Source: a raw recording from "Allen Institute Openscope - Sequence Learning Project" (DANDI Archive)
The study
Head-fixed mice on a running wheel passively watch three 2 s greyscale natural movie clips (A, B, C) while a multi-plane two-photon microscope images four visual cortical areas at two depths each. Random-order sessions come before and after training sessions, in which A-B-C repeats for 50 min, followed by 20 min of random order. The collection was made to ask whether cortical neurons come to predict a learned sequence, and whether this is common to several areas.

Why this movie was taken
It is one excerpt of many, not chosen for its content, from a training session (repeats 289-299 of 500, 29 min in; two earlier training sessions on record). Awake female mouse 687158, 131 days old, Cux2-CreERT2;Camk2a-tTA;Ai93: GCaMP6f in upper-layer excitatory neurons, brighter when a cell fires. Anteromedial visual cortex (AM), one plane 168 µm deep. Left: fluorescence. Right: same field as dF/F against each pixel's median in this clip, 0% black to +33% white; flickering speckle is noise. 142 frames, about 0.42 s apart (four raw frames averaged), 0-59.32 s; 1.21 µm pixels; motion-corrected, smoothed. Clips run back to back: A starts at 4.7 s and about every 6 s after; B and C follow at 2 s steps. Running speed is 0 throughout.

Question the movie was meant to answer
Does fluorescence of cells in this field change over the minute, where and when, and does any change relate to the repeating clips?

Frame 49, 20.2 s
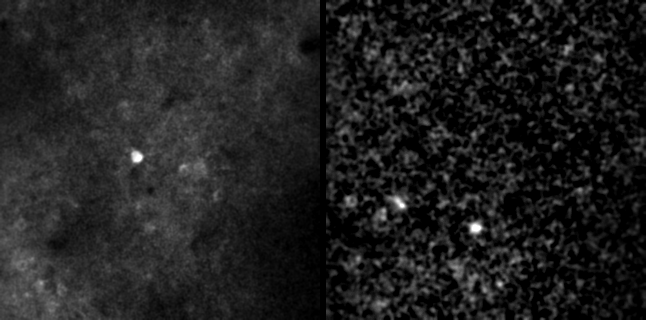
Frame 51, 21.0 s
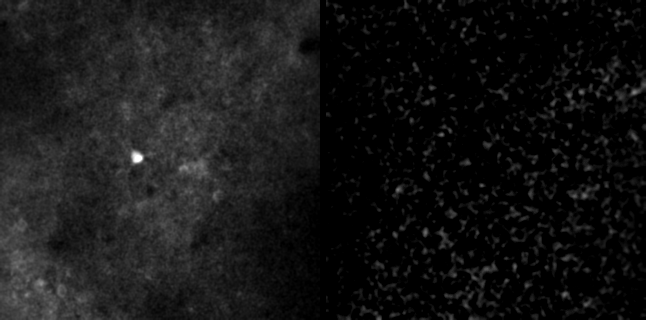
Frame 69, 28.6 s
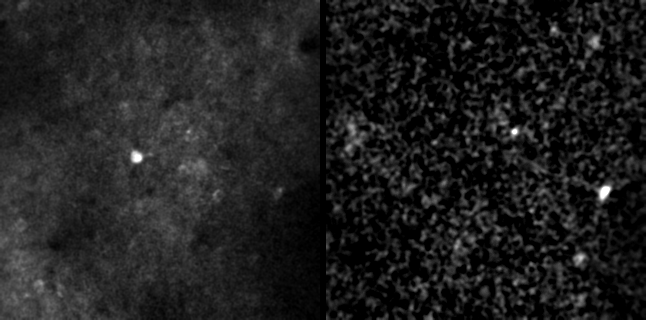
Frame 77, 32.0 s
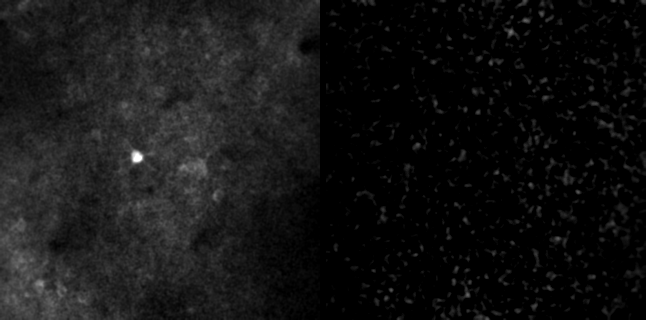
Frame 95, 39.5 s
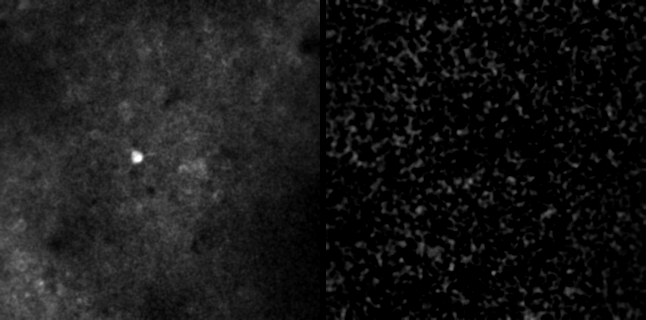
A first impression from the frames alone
The same neuron fires strongly twice, but calcium fills a wide dendritic tree only once. Seen: two strong dF/F events fall at the same place to within about a pixel on the contact sheet. At 23.6 s the soma is surrounded by many branching patches and streaks running both ways from it. At 37.0 s the soma's saturated spot is at least as large, yet only one short thin process is lit. A neighbouring soma at 35.3 s, part of the longest spell of activity in the clip, also shows almost no lit process. Known: dendritic calcium depends on back-propagating spikes, local synaptic input, NMDA or plateau events and inhibition, so it need not follow somatic calcium. Inference: dendritic invasion may differ between events in one cell, for example through dendritic inhibition or coincident input. Other explanations are a small focus change, a different moment within the burst, or neighbouring cells' processes. The notes treat both events as bursts with dendrites and do not compare them.

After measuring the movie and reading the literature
Lit dendrite tree belongs to the neighbouring neuron
A nerve cell seemed to fill its branches with calcium in only one of two bursts, but the branches most likely belong to a second cell touching it, which fired only the first time and lit the same branches without the first cell in seven events on two other days.

The reader saw one upper-layer neuron fire strongly twice, with a wide dendritic tree lit only the first time, and proposed that spikes invade its dendrites differently from event to event. The pixels bear out the contrast but not the attribution.

First, what could not be run: there is no z-stack, full frame rate or whole session, and the two cells fire together only once in three minutes of film. So a contribution of A's own dendrites to that event cannot be excluded.

Soma A rises to about the same peak at frames 57 and 89 (1518 and 1666 raw units, quiet scatter about 100, not clipped). The tree is real and confined to 57-58: cross-selected masks give 265-316 units, against about 20 +/- 25 at 89. No focus or lateral shift was detected. What the contact sheet hid is a second soma, B, touching A, lit at 57-58 and silent at 89. The first event is two neurons; the second, at this place, is one.

Two other recordings of the same field, three days before and one day after, decide it. Over the three movies the tree lights 8 times. B is active in 7 of 8, and at 2.2 noise units in the eighth; A is active in 1 of 8. Three A events come without B, and 0 of 3 light the tree. The tree's shape outside the somata matches event 1 (r = 0.50 and 0.34; shifted copies at most 0.15), and the next day its branches meet at B.

Against this: one of 8 B episodes, already under way at a clip start, shows no tree; B often outlasts the tree; and in the earlier movie the tree's frame-by-frame correlation with B (0.32) is no better than with A (0.37). Slower somatic decay would explain the outlasting, but that is inferred. A third cell co-active with B remains possible, at about 5%. The short process the reader saw under A is weak at 89 (2.8 noise units) and also lights with B alone, so it is not assigned.

Averaging four raw frames (0.42 s) hides which cell fired first, and merges two touching cells into one spot; the saturated dF/F panel does the same. A one-minute excerpt left only one joint event, which is why the mistake was easy.

The committed reading, about 90% likely and claimed for this pair of cells only, is that the neighbour's dendrites were credited to the wrong soma. Such misattribution is a known problem (PMC8815790); somatic events failing to reach dendrites are known in layer 5 (PMC6974354), but this is not shown to be a case. The record mentions nothing of this and no source paper was found. Clip phase was not tested.

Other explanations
1. Variable dendritic invasion of A (the reader's idea): about 0.03. For: equal A peaks, no tree at 89. Against: 7 of 7 tree events on other days come without an A event. Only one event has both cells, so a contribution from A to it cannot be excluded.
2. Longer burst in A: about 0.01 for the tree. Event 1 lasts 3 frames (56-58) against 2 (89-90). Duration did not predict a lit surround in six movies (rho -0.03 to 0.16, all p > 0.1), and trees occur without A.
3. Focus or lateral shift: about 0.01. Normal texture, shifts at most 0.25 px.
4. A third, out-of-plane cell co-active with B: about 0.05. For: B often active without the tree, tree/B ratio differs between days, one tree event with B at 2.2. Against: the branches meet at B the next day. It would refute the reader's idea equally.
5. Clipping or noise: excluded by a check and the cross-selected masks in a check.

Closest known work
Nearest, PMC8815790 (passages opened): TUnCaT. Same: adjacent neurons and dendrites contribute activity that is not the cell's own, told apart by spatial profile. Differs: it corrects soma traces; here a neighbour's tree was credited to the wrong soma. Nothing is left as new in kind.
PMC6974354 (passages opened): V1 layer 5, about 40% of somatic events attenuate toward the tuft. Same as the proposed idea; differs in layer and method, and does not apply once B is included.
PMC6821494 (passages opened): motor cortex dendrites; almost no independent events in L2/3. Consistent with the tree following its own soma.
PMC8979587 (passages opened): L2/3 branch-specific failure of spike-evoked calcium, measured by patch and uncaging; fixed by branch, not event to event.
PMC13050696 (abstract only): review of variable back-propagation.

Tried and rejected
Radial ridge voting for where the tree converges favoured B's side but failed on two control cells with clear dendrites, so it is not used. Regression within the main clip is weak (R2 0.33 A, 0.37 B, 0.50 both) because both cells share event 1. Frame 58/57 ratios (A 0.78, B 1.63, tree 1.02) lie between the cells and decide nothing. Crediting the strip under A to A was withdrawn after a check. The five A-active frames of a check (A 3940, tree 35 +/- 49) include frame 62, with some B, and frame 56, the onset of event 1 itself, so the count now rests on separate events. The survey of ring signal is crude: duplicate detections and crowded neighbours. A check failed on an import. Could not be run: full frame rate, a z-stack, whole session.

